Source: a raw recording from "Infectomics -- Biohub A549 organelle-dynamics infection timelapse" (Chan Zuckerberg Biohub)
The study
Live A549 human lung adenocarcinoma cells carrying fluorescent reporters were imaged in 3D over time on Mantis, a combined label-free and light-sheet microscope, with or without virus. With this marker pair the record lists an uninfected control (well B1, 9 fields) and dengue virus at MOI 5 (well B2, 9 fields).

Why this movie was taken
It is one field of the dengue well, part of a systematic collection on organelle dynamics during infection; it was not chosen for what it shows and may be uneventful. Top panel: fluorescence, green = H2B (nucleus), magenta = CAAX (plasma membrane). Bottom panel: label-free phase of the same field, one plane. 44 frames, 28.1 min apart, from 4 h to 24.13 h after infection (taking the archive's hours post perturbation as the first frame); 0.182 µm per pixel. No channel reports which cells are infected. Fluorescence is a projection that may not span the cells' whole depth, reduced in size, gamma 0.7, fixed contrast; the brightest parts can saturate. Bleaching, drift and focus are uncorrected. Fields of one well can overlap, so they are not independent replicates.

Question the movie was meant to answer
What, if anything, changes in the nuclei, plasma membrane and overall appearance of cells exposed to dengue virus over this period, compared with uninfected cells?

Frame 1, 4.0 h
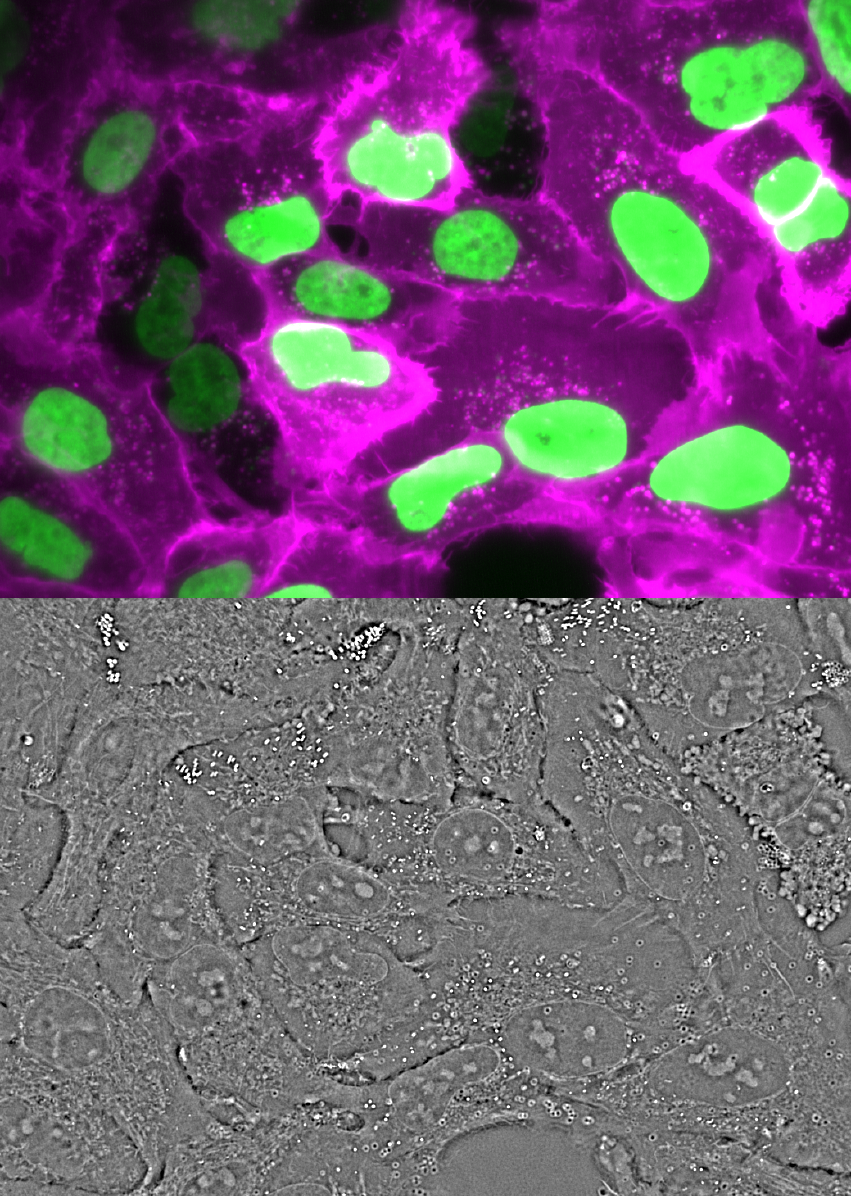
These are A549 cells, a lung adenocarcinoma line of alveolar epithelial origin, growing as a flat, nearly confluent sheet with one cell-free gap. H2B marks chromatin, and CAAX, a lipid-anchored tag, marks the plasma membrane and the vesicles derived from it. In other work, dengue virus enters by endocytosis, fuses from acidified endosomes and replicates on remodelled ER membranes, with new virions usually appearing after about half a day. The experiment asks whether that hidden cycle alters nuclei, membrane or overall cell form. Neither marker reports the virus, so infected cells cannot be picked out.

At 4 h most cells look healthy. They are well spread, keep their contacts and extend fine membrane spikes at their borders, while their smooth-edged interphase nuclei hold prominent nucleoli in phase. CAAX puncta cluster near many nuclei, probably endosomes and lysosomes, which uninfected cells also have. H2B brightness differs widely, most likely through unequal reporter expression, and saturation hides chromatin texture in the brightest nuclei. Several nuclei are lobed, common in this aneuploid line.

One cell or pair at the right stands out: membrane appears to run between two closely apposed nuclei, and its surface is covered in blebs. It may be a stressed cell or a recently divided pair; infection cannot be inferred this early.

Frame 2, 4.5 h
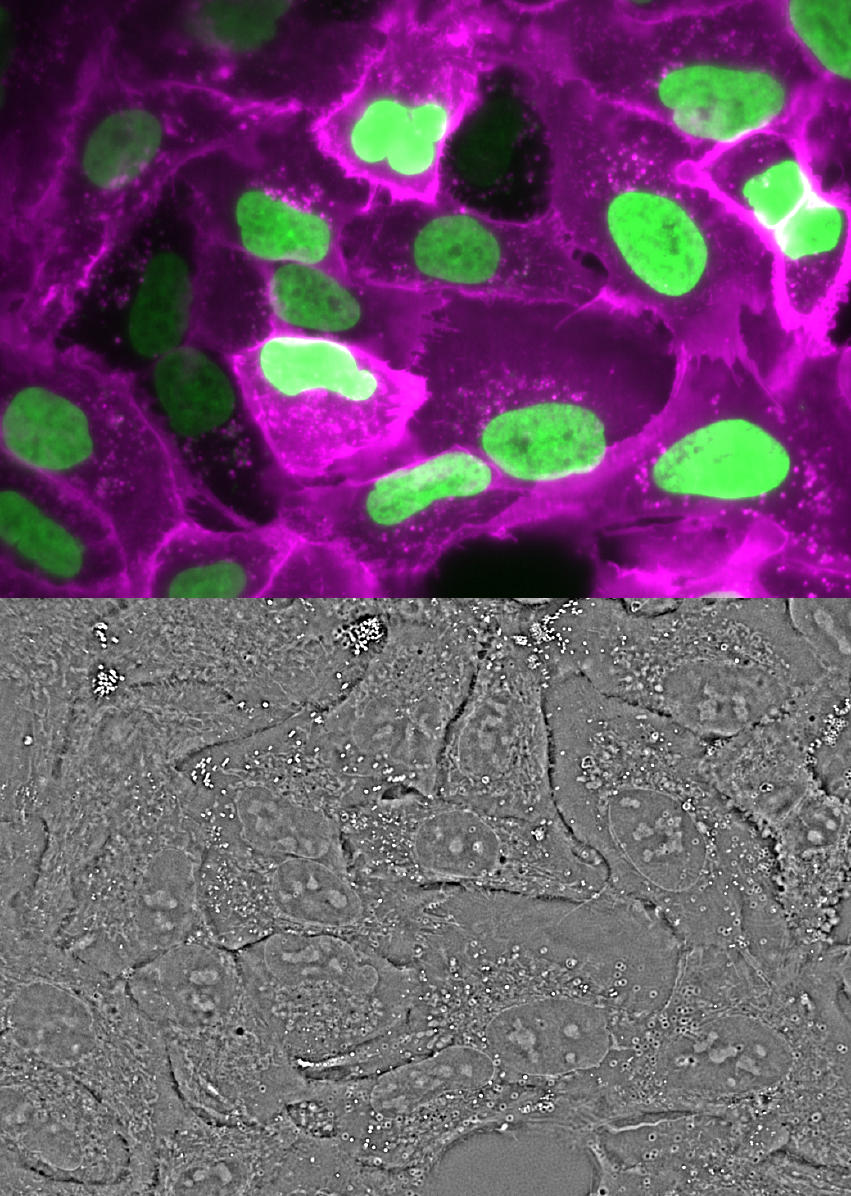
The sheet stays alive and motile, with neighbouring cells remodelling their contacts. Several central nuclei shift one way while others stay put or move the opposite way, so cells are rearranging rather than the whole field simply drifting. Small openings between cells close near the lobed nucleus at the top, while another appears beside the central cell. This is ordinary junction and lamella turnover, probably actin-driven.

The blebbed cell or pair at the right is recovering: far fewer blebs stud its surface in phase, and its edges look smoother. Bright CAAX still separates the two nuclei, which contain nucleoli. This makes a recently divided pair respreading more likely than a dying cell, although division itself was not seen.

H2B is dimmer in most nuclei, revealing mottled chromatin and nucleolar voids previously hidden by saturation; bleaching or focus probably explains this better than a chromatin response. The top lobed nucleus looks more deeply clefted, perhaps reshaped as its cell narrows. Nothing here points to dengue.

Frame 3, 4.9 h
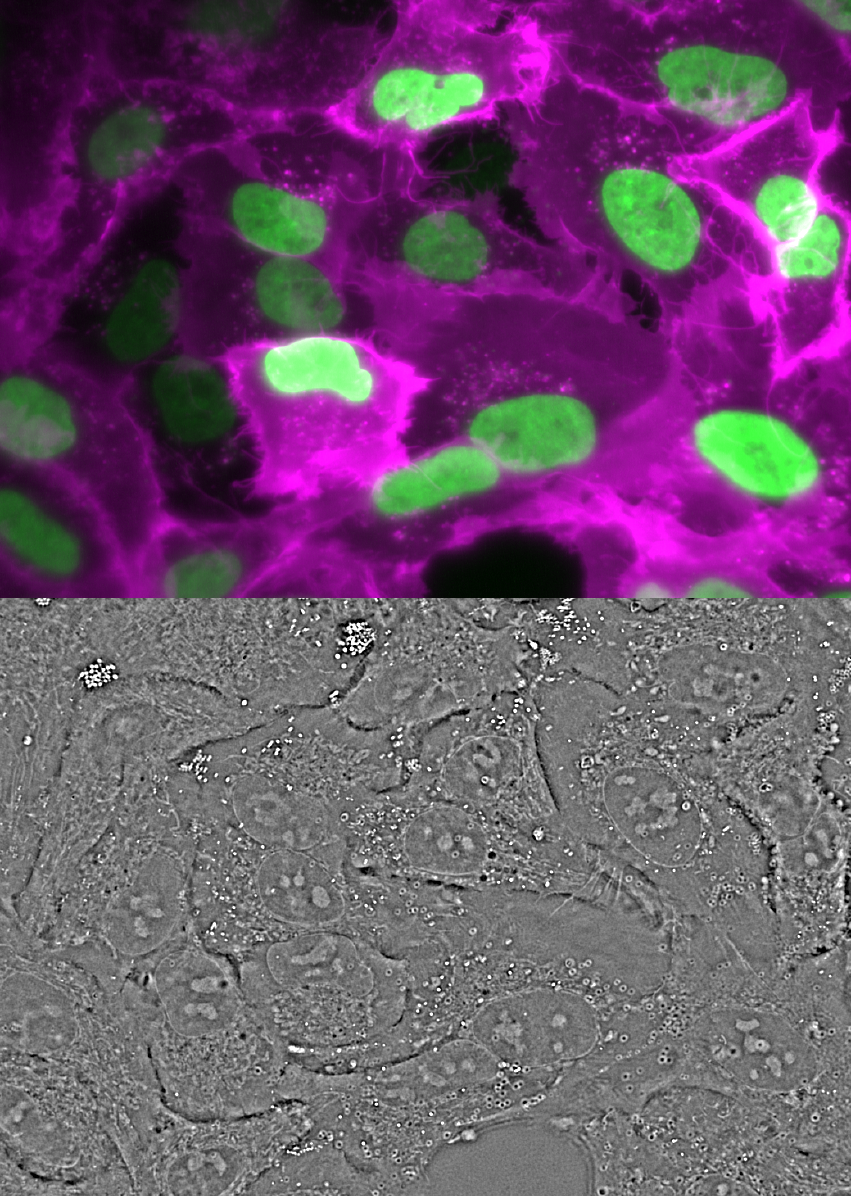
Neighbouring cells keep pulling on and remodelling their contacts. Beside the central right cell, the CAAX-dark opening is larger and ragged, and fine parallel strands there in phase look like retraction fibres, left where a margin withdraws but its adhesions hold. Phase shows no smooth-floored hole like the true gap at the bottom of the field, so the patch is not necessarily bare substrate; a poorly labelled cell may lie beneath. Near the top, neighbours' membrane now covers much of the weakly labelled cell's territory, probably through lamellae sliding over or under it.

The top lobed nucleus has stretched from a compact cloverleaf into an elongated form as its cell lengthens sideways. Such rapid reshaping favours mechanical deformation by the cytoskeleton over nuclear fragmentation.

The right-hand pair continues to recover: both nuclei are rounder, and the surrounding membrane spreads into pointed protrusions. This fits daughters respreading after division, still unproven.

Thin CAAX strands now cross several nuclei while puncta look softer; a focus shift toward the upper surface could explain both, so neither counts as vesicle loss. Nothing specific to dengue is apparent.

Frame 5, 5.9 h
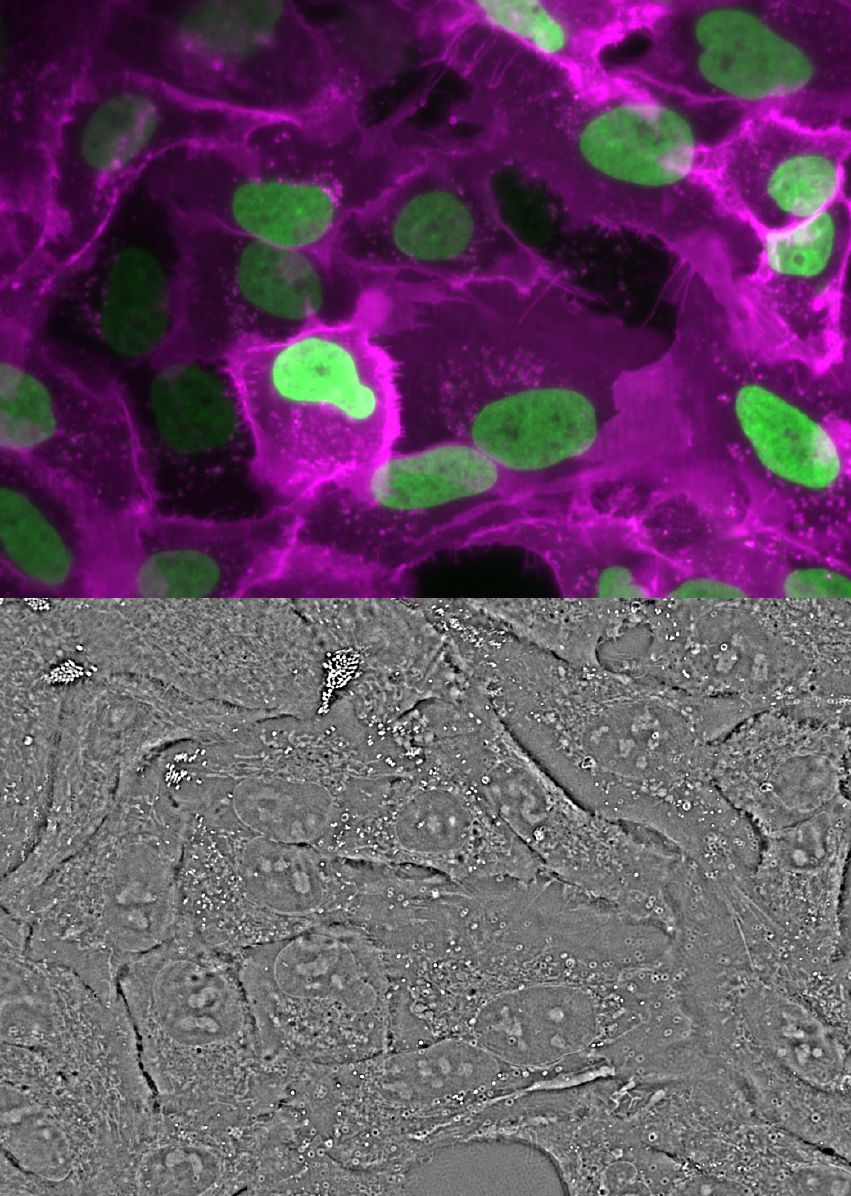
The sheet is rearranging faster, with cells changing neighbours. The weakly labelled cell near the top stretches diagonally and slides down between its neighbours, nucleus first visibly displaced and then flattened into a narrow oval. In phase its granular cytoplasm fills much of the widening CAAX-dark area beside the central right cell, and faint puncta lie there too. That area is therefore mostly a poorly expressing cell being uncovered as brighter neighbours withdraw, not bare substrate. Fine fibres at 5.4 h, fewer by 5.9 h, mark the retreating margins.

The lobed-nucleus cell crawls out past the top edge, trailing long membrane threads, and its nucleus elongates again, supporting mechanical reshaping. The bright square cell's nucleus rounds up but keeps a side knob, probably an existing lobe.

The right-hand pair's nuclei move apart with a continuous membrane between them, strengthening the case for two separate cells. By 5.9 h a faint round H2B body 2–3 µm across lies beside the lower nucleus, probably a micronucleus left by faulty chromosome segregation.

This motility is ordinary for A549 cells and cannot be attributed to dengue.

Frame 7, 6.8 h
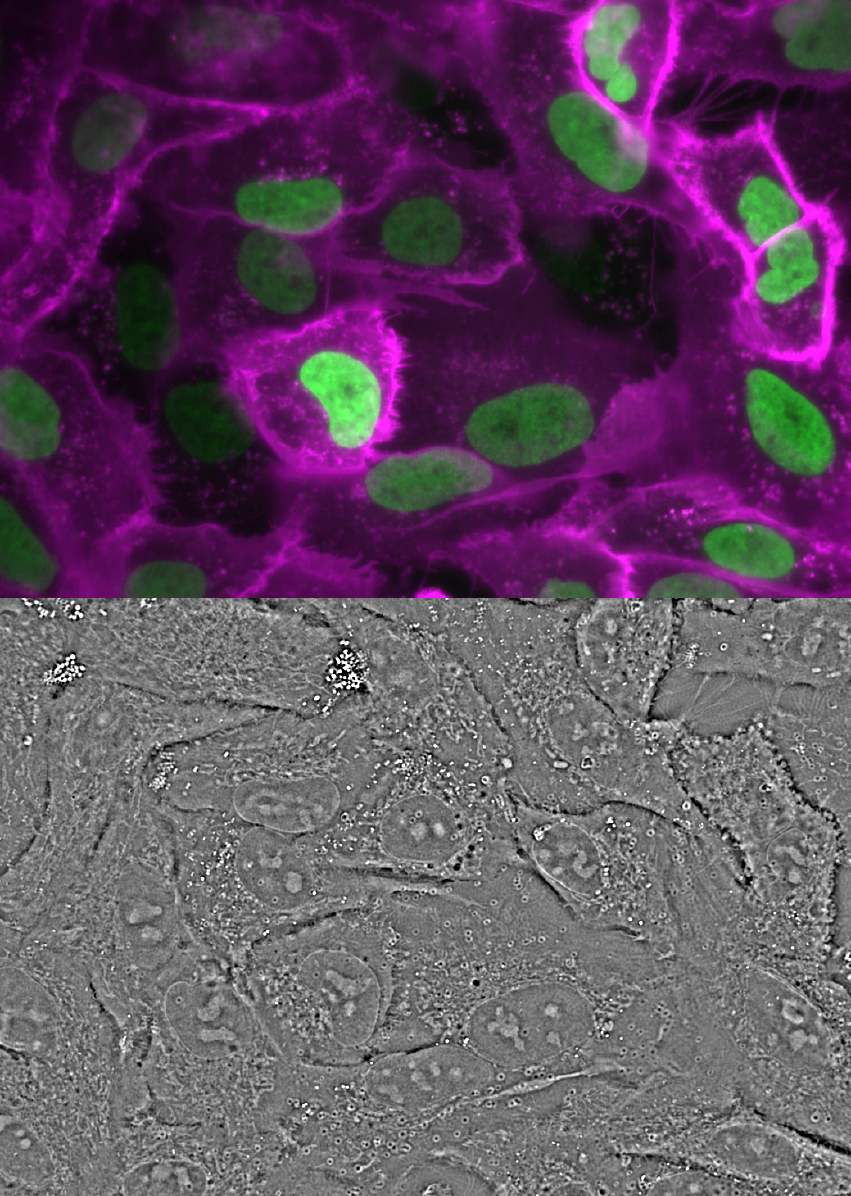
The sheet keeps exchanging cover for bare substrate. Cells spread over most of the gap at the bottom within an hour, while a new one opens at the upper right between the lobed-nucleus cell and the pair. Both retract from it, leaving fans of fine fibres across smooth, apparently cell-free substrate in phase.

The lobed-nucleus cell has reversed and crawled back into view, its nucleus drawn out with one rounded lobe budding from the end that leads into the sheet. In the bright square cell, the nuclear knob merges into a kidney-shaped nucleus, showing it was a continuous lobe rather than a fragment. The weakly labelled cell's nucleus rounds up after its squeeze, and scattered CAAX puncta within its dark outline support poor expression. Such reversibility points to cytoskeletal forces acting on deformable nuclei.

The right-hand pair stays joined: the upper cell briefly compacts, then spreads again, with membrane still separating the nuclei, the lower of which is now indented. The probable micronucleus stays beside it as a smooth round body about 3 µm across.

Nucleoli persist and nothing visible points to dengue injury.

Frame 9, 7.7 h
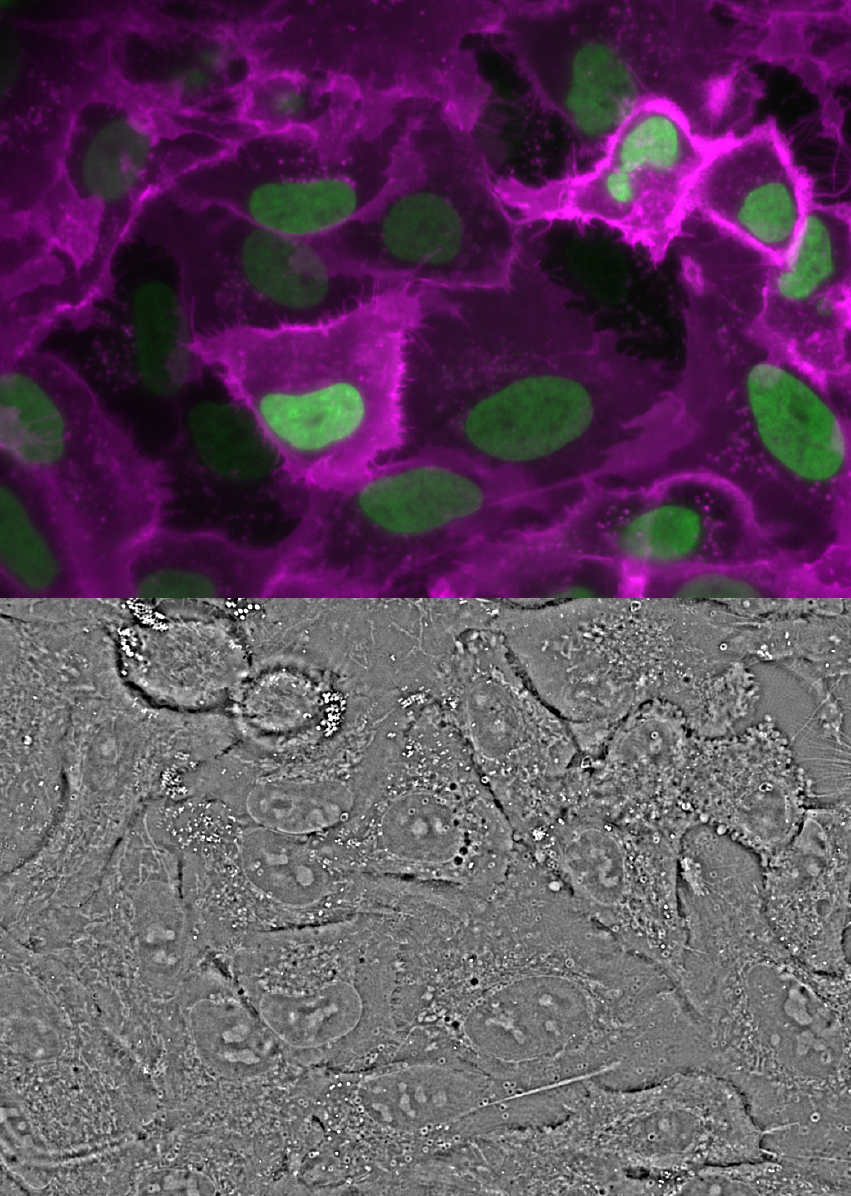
One cell near the upper left divides. Around 7.3 h it stands rounded and halo-rimmed in phase, with retraction fibres beside it, and by 7.7 h two unequal round cells sit side by side there. H2B is faint but shows compact chromatin in both, that of the larger cell in two lumps, which favours mitosis over death with fragmentation. At least one cell in this exposed well therefore still cycles; whether it is infected is unknown.

The lobed-nucleus cell crawls down toward the weakly labelled cell, sending out a spiky lamella sideways and pressing against the pair's upper cell. Its round nuclear lobe stands apart from the main nucleus at 7.3 h and meets it again at 7.7 h, so a thin bridge probably joined them throughout. A second poorly labelled cell, just beside it, draws into a blebbed spindle at 7.3 h and is respreading by 7.7 h. The neighbours' margin over the weakly labelled cell becomes scalloped, while that cell keeps its nucleoli.

The pair's lower nucleus moves away from the upper one and keeps its probable micronucleus. The bright square cell's kidney-shaped nucleus swings to lie sideways, probably turned by cytoskeletal forces.

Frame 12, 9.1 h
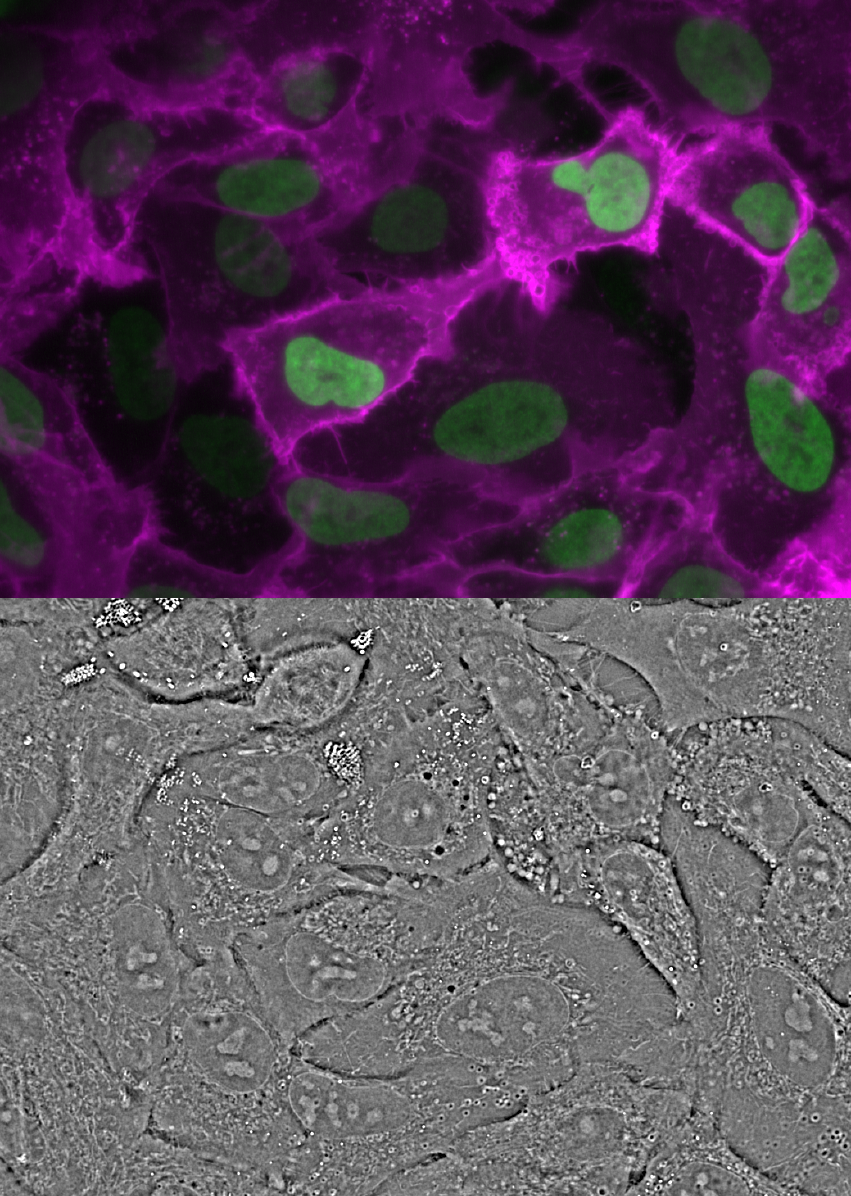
The lobed-nucleus cell is crawling toward the sheet's centre with a bubbling front. It re-extends after 7.7 h, and from 8.7 h CAAX rings crowd its forward margin, matching round bodies there in phase. These are probably blebs, pushed out where membrane detaches from the actin cortex, though macropinosomes are possible. Bleb-rich edges occur in motile as well as stressed cells. Its nucleus swings round, its small lobe still joined by a narrow neck.

The bright square cell extends a corner until it touches this cell, while its opposite side narrows and its nucleus turns diagonally. The large central cell spreads a smoother margin, and the weakly labelled cell is squeezed into a spindle.

Of the two daughters at the upper left, the larger flattens while the smaller stays a thick, halo-rimmed oval. Nuclei have re-formed in both by 8.2 h, the larger cell's two-lobed, completing the division. The small H2B body beside the pair's lower nucleus persists, consistent with a micronucleus. Another cell spreads over the upper-right gap. None of this is specific to dengue.

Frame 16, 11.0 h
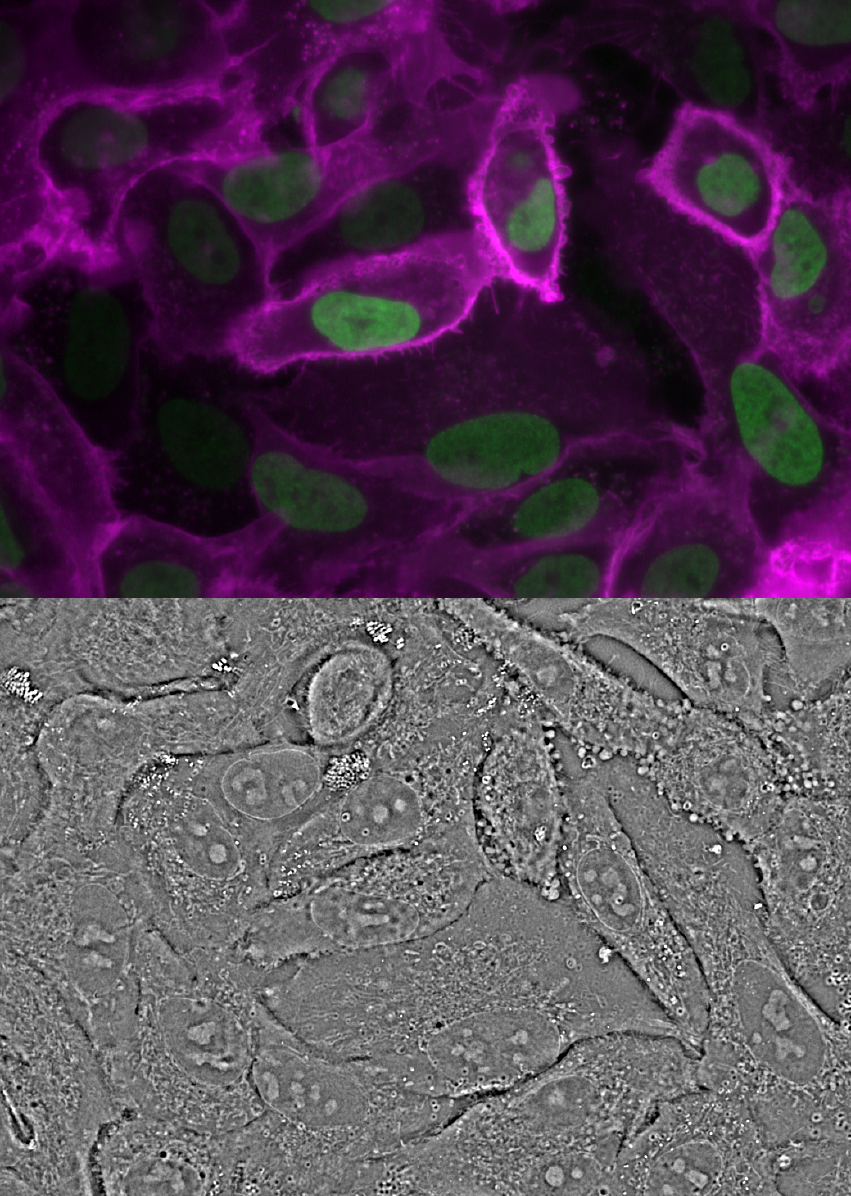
The lobed-nucleus cell has abruptly pulled in its broad front. Until 9.6 h it keeps its bubbling margin, but by 10.1 h it is a compact oval, parted from the pair's upper cell and leaving fine retraction fibres behind. Actomyosin contraction with release of adhesions probably drives this. Blebs persist on its edge to 11.0 h without breakup, so it may be stressed, but death is not shown.

Its small nuclear lobe now looks separate from the main nucleus and fades by 11.0 h, while the main nucleus looks smaller. The thickened cell may have lifted chromatin out of the imaged depth, so neither fragmentation nor H2B loss is established.

The bright square cell stays joined to it and draws into a spindle, nucleus smoothing to an oval, which fits tension along that axis. The pair's upper cell also compacts.

The smaller daughter at the upper left remains domed, so its respreading after division is incomplete or stalled. Contraction and blebbing are not specific to dengue.

